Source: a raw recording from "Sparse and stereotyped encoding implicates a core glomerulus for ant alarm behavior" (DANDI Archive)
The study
The authors image odour-evoked calcium signals in the antennal lobe, the brain's first smell centre, of living clonal raider ants (Ooceraea biroi). They ask how alarm pheromones are represented across glomeruli and how alike this is between individuals.

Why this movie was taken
It is one of many recordings, each with one odour (alarm pheromone, general odorant or paraffin oil control), and belongs to the unilateral alarm pheromone set. Nobody chose it for what it shows. A worker aged 91-98 days (ObirOrco-QF2, 15xQUAS-GCaMP6s, ie1-DsRed) receives 12% 4-methyl-3-hexanol from 2.3 to 7.3 s. GCaMP6s in olfactory sensory neuron axons brightens as calcium rises. Right antennal lobe; up is lateral, right is anterior, though the picture may be rotated or mirrored. Left panel: fluorescence, dim planes brightened. Right panel: largest dF/F among the planes against the first two volumes, black 0% or less, white +336%; falls are not shown, and movement or depth drift can cause speckle, patches or bright edges. Two-photon, 40 volumes at 0.83 per second (about 1.2 s per frame), 0-47.18 s. Maximum projection of 8 of 33 planes (35-140 µm deep, 15 µm apart), so depth is lost; sideways movement corrected per plane. Pixel 0.385 µm.

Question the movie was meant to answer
Does calcium change in the antennal lobe around this odour pulse, and if so where, when and for how long?

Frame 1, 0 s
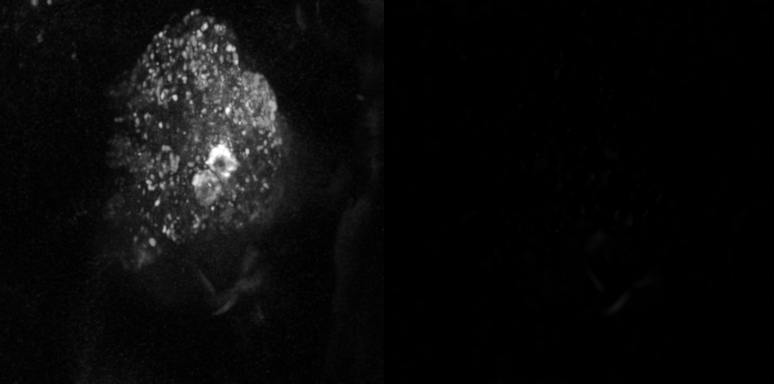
The antennal lobe is at rest, about two seconds before the alarm pheromone arrives. Olfactory sensory neurons in the antenna send their axons here. In insects generally, axons carrying the same odorant receptor converge on one glomerulus, where they synapse onto projection neurons and local interneurons; clonal raider ants have roughly 500 glomeruli. Orco, the shared co-receptor, drives GCaMP6s in these sensory neurons, so the signal reports calcium in the input axons, not in the lobe's output cells. When an odorant opens the receptor channels, spikes travel to the terminals and calcium enters through voltage-gated channels, triggering transmitter release. The pulse of 4-methyl-3-hexanol will test which glomeruli receive that input, and for how long.

Resting fluorescence outlines the lobe. Small bright puncta fill much of it, probably axon varicosities, though autofluorescent granules are possible in an old worker. A ring-shaped glomerulus and its rounder neighbour stand out in the centre, as does a larger domain at the anterior edge. Their brightness could mean denser axons, more sensor or higher resting calcium; it does not show odour tuning. The dF/F panel is nearly black, as expected for a volume that helps define the baseline, so it cannot exclude steady spontaneous firing.

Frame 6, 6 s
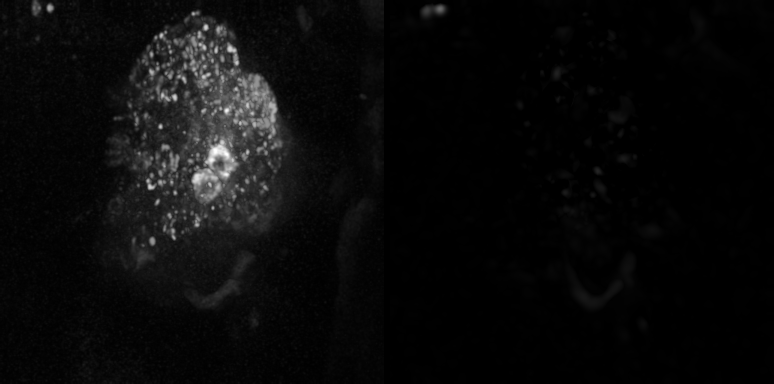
The sensory axons show no clear calcium response yet, although the alarm pheromone has been on for nearly four seconds. GCaMP6s usually reports a strong burst of spikes within a second or so, so a well-driven glomerulus should already be brightening as a whole and staying bright. Instead, dF/F is faint and scattered: a weak patch near the central pair around odour onset fades over the next volumes, and small specks change place from volume to volume.

Movement or depth drift probably explains most of this. A curved structure medial to the lobe shifts and changes shape, starting before the odour, and granules appear outside the lobe at 6 s. The ring-shaped glomerulus looks slightly dimmer, which could be drift as well as lower calcium.

Silence here does not mean the ant cannot smell the odour. Responding glomeruli may lie between the sampled planes, respond weakly, or receive the odour late.

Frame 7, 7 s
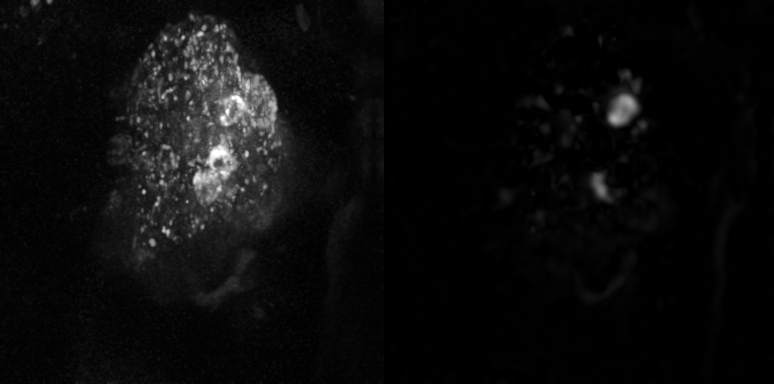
Olfactory sensory neurons feeding two sites in the lobe are now probably firing strongly, and they begin together. Between the central pair and the large anterior domain, a ring of axon terminals stands out from tissue that was inconspicuous at 6 s, and dF/F jumps to about 130% across one compact, glomerulus-sized patch. This fits axons with a shared receptor taking up calcium together. In bees, sensory terminals occupy the cortex of most glomeruli and spare the core (PMC3807565), which could explain the ring.

A very faint patch at this site at 6 s may have been the start, so my earlier "no clear response" probably caught the onset. The delay of about four seconds more likely reflects slow odour delivery than slow axons; in similar recordings from this species, responses are typically not detected in the first five volumes either (PMC11265976).

The second site is a crescent over the anterior side of the rounder central glomerulus. It rises from about 14% to nearly 120% in the same volume. The medial structure made similar swings at 4-6 s without producing it, so a shifted edge is a poor explanation. It could be part of that glomerulus or a small one above or below it. Most of the lobe shows only weak specks, suggesting sparse input.

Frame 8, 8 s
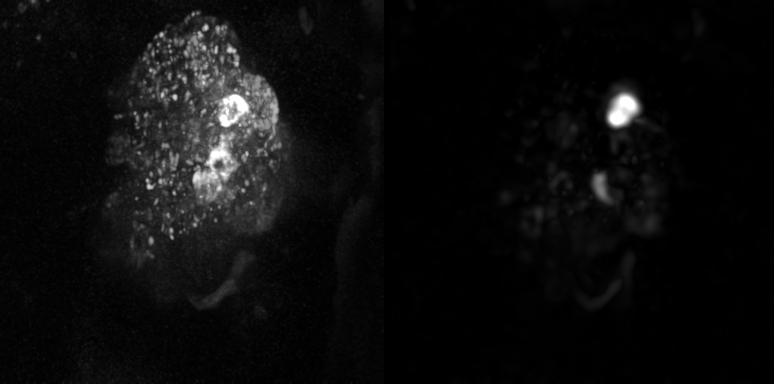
Calcium in the main glomerulus's sensory axons is still climbing steeply, although the odour valve closed about a second ago. Its mean dF/F has doubled since 7 s, from about 130% to 260%, and parts reach the top of the scale, while its outline has hardly changed. The same terminals are filling with more calcium, and input is not spreading into the immediate surroundings. The late rise probably combines odour still reaching or lingering around the antenna with GCaMP6s lagging behind the spikes.

The ring of axons is now complete, and dF/F peaks in two lobes around a weaker core. Terminals may concentrate in the rim, leaving the core to other neurites, but two adjoining glomeruli remain possible. A faint streak leaving its anterior-medial side could be incoming axons.

The crescent in the rounder central glomerulus also gains calcium, from about 120% to 140%. It climbs less steeply than the main site, but it is a clear second response. Elsewhere, several diffuse patches in the posterior and medial lobe begin to rise to about 20-30%, so a few other inputs may be weakly active, while strong input remains sparse.

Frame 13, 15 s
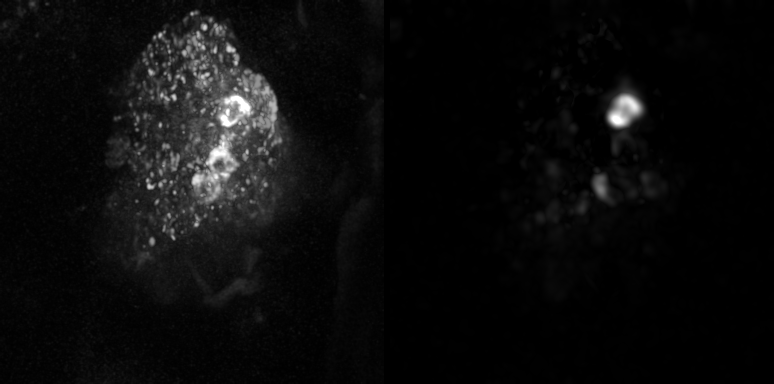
The sensory axons at both responding sites reach their calcium peak at about 10 s, then begin to recover. The main glomerulus stays near the top of the scale until about 12 s, though display clipping hides its true peak, and by 15 s it has lost about a quarter of its measured maximum, nearly eight seconds after the valve closed. GCaMP6s typically decays within a couple of seconds of the last spikes, so the axons probably kept firing, perhaps because odour lingered; slow calcium clearance could add to this. The core dims first, leaving two bright lobes on the rim, as expected if terminals are denser there.

The crescent in the rounder central glomerulus peaks with the main site, at roughly 170%, and falls to about 120% by 15 s. This shared rise and decline supports real input to a second site; its jumps from volume to volume suggest that small depth shifts also affect it. Weaker patches around the posterior and medial lobe reach about 25-45% near 10 s and then fade, which fits weak recruitment of other axons better than passing specks.

The main signal barely changed when the medial structure shifted between 8 and 10 s, supporting real calcium entry. The anterior-medial streak vanished while the glomerulus stayed bright, making incoming axons a less likely explanation.

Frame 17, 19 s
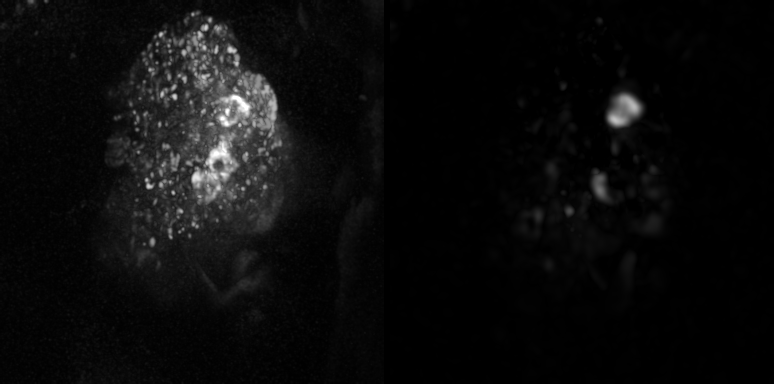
The sensory axons in the main glomerulus are losing calcium slowly and smoothly, yet remain well above baseline about 12 s after the valve closed. Their dF/F falls from about 220% to 155%, without a sudden drop. Sensor decay alone should be faster, so spiking is probably tapering off rather than having stopped, as lingering odour clears; slow calcium extrusion from heavily loaded terminals could also contribute. Adaptation may matter less, since in flies calcium in these axon terminals is sustained even while firing at the antenna adapts (PMC6581506). The decline continues steadily while the medial structure shifts back and forth, which again argues against drift as its cause.

Both rim lobes fade together and the core stays dimmer. This fits one axon population sharing a receptor, though two similarly tuned neighbours would look alike.

The crescent in the rounder central glomerulus falls less over these seconds and jumps between volumes, but it too is now well below its peak, at about two-thirds. It still looks like a weaker second response with movement added on top. The other weak patches keep fading or flickering, so no new site is clearly recruited.

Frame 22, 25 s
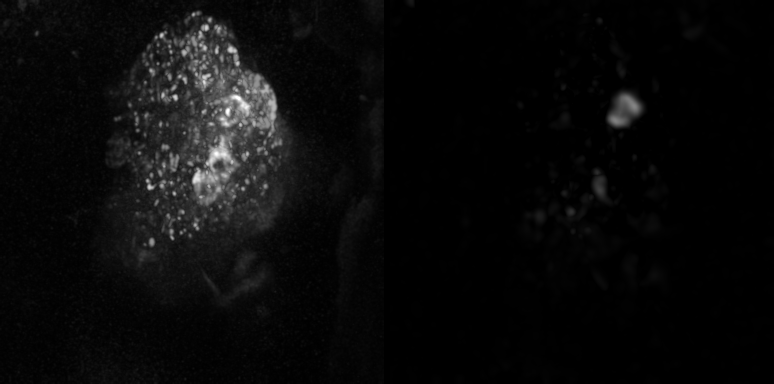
The sensory axons in the main glomerulus are still unloading calcium slowly, and they have not returned to rest about 18 s after the valve closed. Their dF/F loses another third over these six seconds, from about 155% to 100%, much the same fractional loss as in the preceding interval, and the axon ring dims in the fluorescence. So long a tail is hard to explain by GCaMP6s decay alone. Residual odour probably keeps some receptors active, with slow calcium clearance possibly adding to it. If spiking does persist, the terminals may still be releasing some transmitter onto projection neurons, but this sensor cannot show that.

The decline passes undisturbed through 22 s, when the medial structure swings into a bright arc, so tissue motion is not driving it. The crescent in the rounder central glomerulus weakens, partly recovers by 24 s, then drops to about 60%, a third of its peak. It does not jump with the arc at 22 s, and its overall loss resembles that of the main site, as expected of a second odour response; its unevenness suggests that small depth shifts carry it partly in and out of the sampled planes. No other glomerulus shows a sustained rise, so the visible response remains sparse.

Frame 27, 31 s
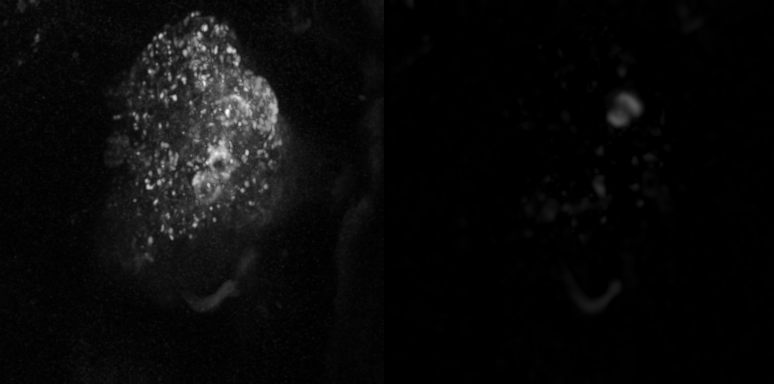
The sensory axons in the main glomerulus keep clearing calcium at an almost unchanged fractional rate. Their dF/F loses about another third over these six seconds, to roughly 65%, and remains clearly above baseline about 24 s after the valve closed. From 15 s onward, the decline has followed nearly one exponential with a time constant of about 14 s, rather than a fast phase followed by a flat tail. A single slow process probably sets this pace, such as odour leaving the antenna or its surroundings, or slow extrusion from loaded terminals; tracking the odour concentration at the antenna could help separate these. The two rim lobes still outlast the core.

The crescent in the rounder central glomerulus brightens to 28 s, then fades to about a fifth of its peak, matching the main site. Its fade begins at 29 s, before the medial structure swings from a V into an arc at 30-31 s, so that swing cannot be the main cause. Smaller depth shifts may still explain its rebound. The arc's own new dF/F follows its change of position, so it is not evidence of a late odour response.

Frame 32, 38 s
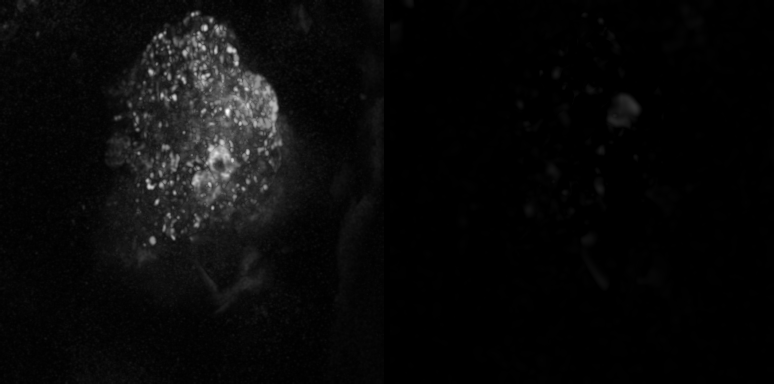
The sensory axons in the main glomerulus move closer to rest, though their calcium is still above baseline about 30 s after the valve closed. Their dF/F halves over these six seconds, to about 30%, a faster fractional loss than before, and the axon ring sinks back into the surrounding tissue. Residual firing is probably waning as the last odour clears, while the terminals pump out remaining calcium. The whole lobe has also dimmed by roughly a tenth since the start, through bleaching or depth drift, so dF/F now understates what calcium remains and the apparent acceleration may be partly false.

The rim lobes fade but do not disappear: at 38 s the core still shows only about half their dF/F, and the lobe nearer the anterior domain is now the brighter. This persistent pattern fits terminals concentrated in the rim of one glomerulus, but it equally fits two adjoining glomeruli.

The crescent in the rounder central glomerulus has faded to 20% or less and flickers near the level of passing specks, so it can no longer be told from movement. No other glomerulus is recruited.

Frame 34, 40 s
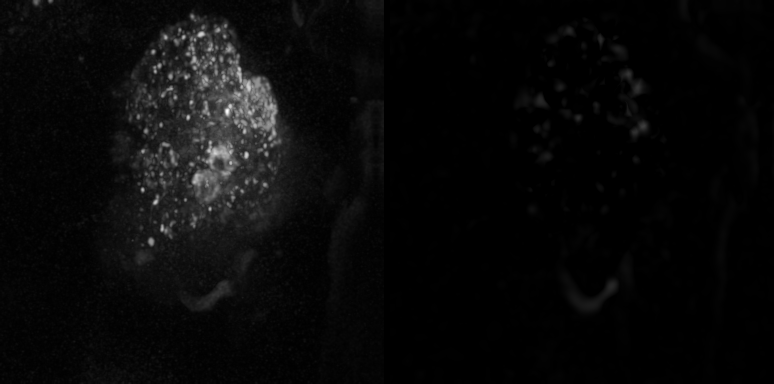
The brain has probably moved in depth or tilted, so the sudden loss of the response at 40 s does not show that the sensory axons have finished clearing calcium. At 39 s the responding glomerulus was still a dim patch in dF/F, continuing its slow decline about 32 s after the valve closed. One volume later the patch is gone, too abrupt a break from that gradual tail to be calcium extrusion alone.

At the same moment, granules across the lateral and posterior lobe take up a new pattern, the rounder central glomerulus shows more of its body, and the medial structure becomes an arc. This shift is larger than earlier swings, which the response survived. Muscle contraction or haemolymph pumping probably drives it.

The scattered dF/F specks accompany these displaced granules and do not fill glomeruli, so they are not a late wave of odour input. If the tissue settles back, any remaining calcium signal should reappear at the original site.

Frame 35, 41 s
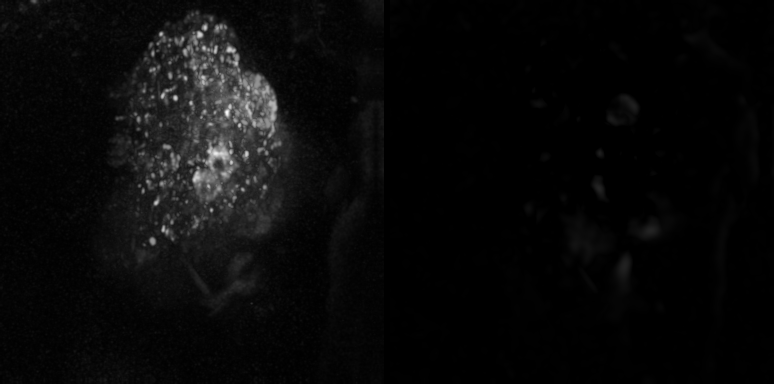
The brain has largely settled back, and the sensory axons in the main glomerulus still hold calcium above baseline about 34 s after the valve closed. Their compact dF/F patch reappears at its original site, between the central pair and the large anterior domain, at about 16%, the level it had at 39 s, and part of its rim shows again in the fluorescence. Axons need not have emptied and refilled within two volumes: the abrupt loss and return fit tissue leaving and re-entering the sampled planes, supporting the movement explanation at 40 s. A fresh burst of spikes is possible but less likely, since no odour was delivered.

The specks over the lateral and posterior granules vanish as the medial structure returns to a V. The crescent in the rounder central glomerulus was lost at 40 s and returns as well, to nearly 30%. Its visibility now depends strongly on tissue position, so this return is no evidence of renewed input. New diffuse patches near the medial edge lie where hazy tissue has come into view, probably from the same displacement rather than late recruitment.

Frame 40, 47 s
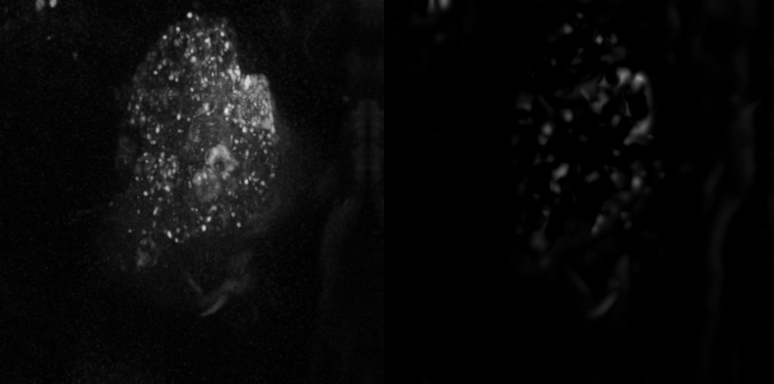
The sensory axons in the main glomerulus have come close to their resting calcium level. Their dF/F patch holds at about 16% to 42 s, falls to about 10% at 44-45 s, where only a trace of the rim is left, and is lost at 46 s, about 39 s after the valve closed. The final disappearance is not purely calcium clearance, because much of the lobe, including the central pair, dims in the same volume, as expected if the brain shifts in depth. Compared with the tissue around it, however, the site has also sunk steadily back to its pre-odour brightness by then, so the response is probably nearly over. Gradual dimming of the whole lobe could hide a small remaining rise.

The crescent in the rounder central glomerulus and the medial patches largely vanish by 42 s, and only faint medial patches return at 46 s; at this stage, displacement explains them better than late input.

The brain then shifts strongly at 47 s. Granules and the anterior domain's edge light up in dF/F, while a faint glomerular outline appears in the fluorescence beside the central pair without filling, so this is not recruitment. Overall, one glomerulus responded late, strongly and for over 30 s, with a weaker partner in the rounder central glomerulus; other weak responses could have been missed.

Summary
Olfactory sensory neurons carry odour information from the antenna into glomeruli of the antennal lobe, and GCaMP6s reports calcium in their axon terminals. At rest (0 s), the lobe shows scattered puncta and a bright central pair of glomeruli. After 4-methyl-3-hexanol begins at 2.3 s, little changes until a faint rise at about 6 s. At 7 s, axons brighten together at two sites: a compact, glomerulus-sized one between the central pair and the large anterior domain, and a crescent in the rounder central glomerulus. Both peak at about 10 s, the main site near the top of the scale (about 285% on average, partly clipped) and the crescent at about 170%. Several weaker patches reach 25-45%. Calcium at the main site then falls with a time constant of about 14 s from 15 to 31 s, reaching about 30% at 38 s, a trace at 45 s and nothing visible at 46 s. The terminals were probably firing less and pumping out calcium. Abrupt changes at 40 and 47 s, when granules and edges light up, are best explained by brain movement.

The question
Yes, calcium changes at two clear sites. Both are absent at 0 s, start between 6 and 7 s, peak at about 10 s and decline in parallel to about a fifth of their peaks at 31 s. The main one outlasts the pulse by more than 30 s; the crescent cannot be told from movement after about 33 s. A second recording of the same odour in this ant shows both sites rising in the same volume, whereas 6-methyl-5-hepten-2-one in the same ant produces no comparable rise at either site. That makes the air pulse or movement alone an unlikely cause, although no paraffin oil control was available. The exact end is uncertain because the lobe dims gradually and moves in the last volumes. Only eight planes are shown, so other responders may be missed, and falls are hidden. Sparse activation agrees with earlier work on related alarm pheromones in this ant (PMC11265976).

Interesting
1. Calcium in the responding axons outlasts the valve by over 30 s. In another ant, an isopropanol response was almost gone about 14 s after the valve closed, so GCaMP6s itself need not be this slow. The tail could keep an alarm signal active, or reflect trapped odour or slow calcium clearance. I am confident of a long tail, not its cause. Measuring odour at the antenna while recording sensory neuron spikes would help separate these.

2. Two rim lobes outlast a dimmer core, which still shows only about half their dF/F at 38 s. In bees, sensory terminals occupy the cortex of most glomeruli and spare the core (PMC3807565), so one glomerulus is plausible, but two similarly tuned neighbours may adjoin. Confidence is low. Finer depth sampling with synaptic staining, or labelling a single receptor's axons, could decide.

3. The ring-shaped central glomerulus is bright at rest and hardly changed at 8 s, but it dims by roughly a third by 33 s, more than the lobe as a whole. It also dims in the repeat with this odour, but shows no such lasting decline with 6-methyl-5-hepten-2-one. Its axons might fire spontaneously and be inhibited, but drift in depth may suffice. Confidence is low. Depth-corrected traces that show decreases, compared with paraffin oil and with GABA receptors blocked, would test this.

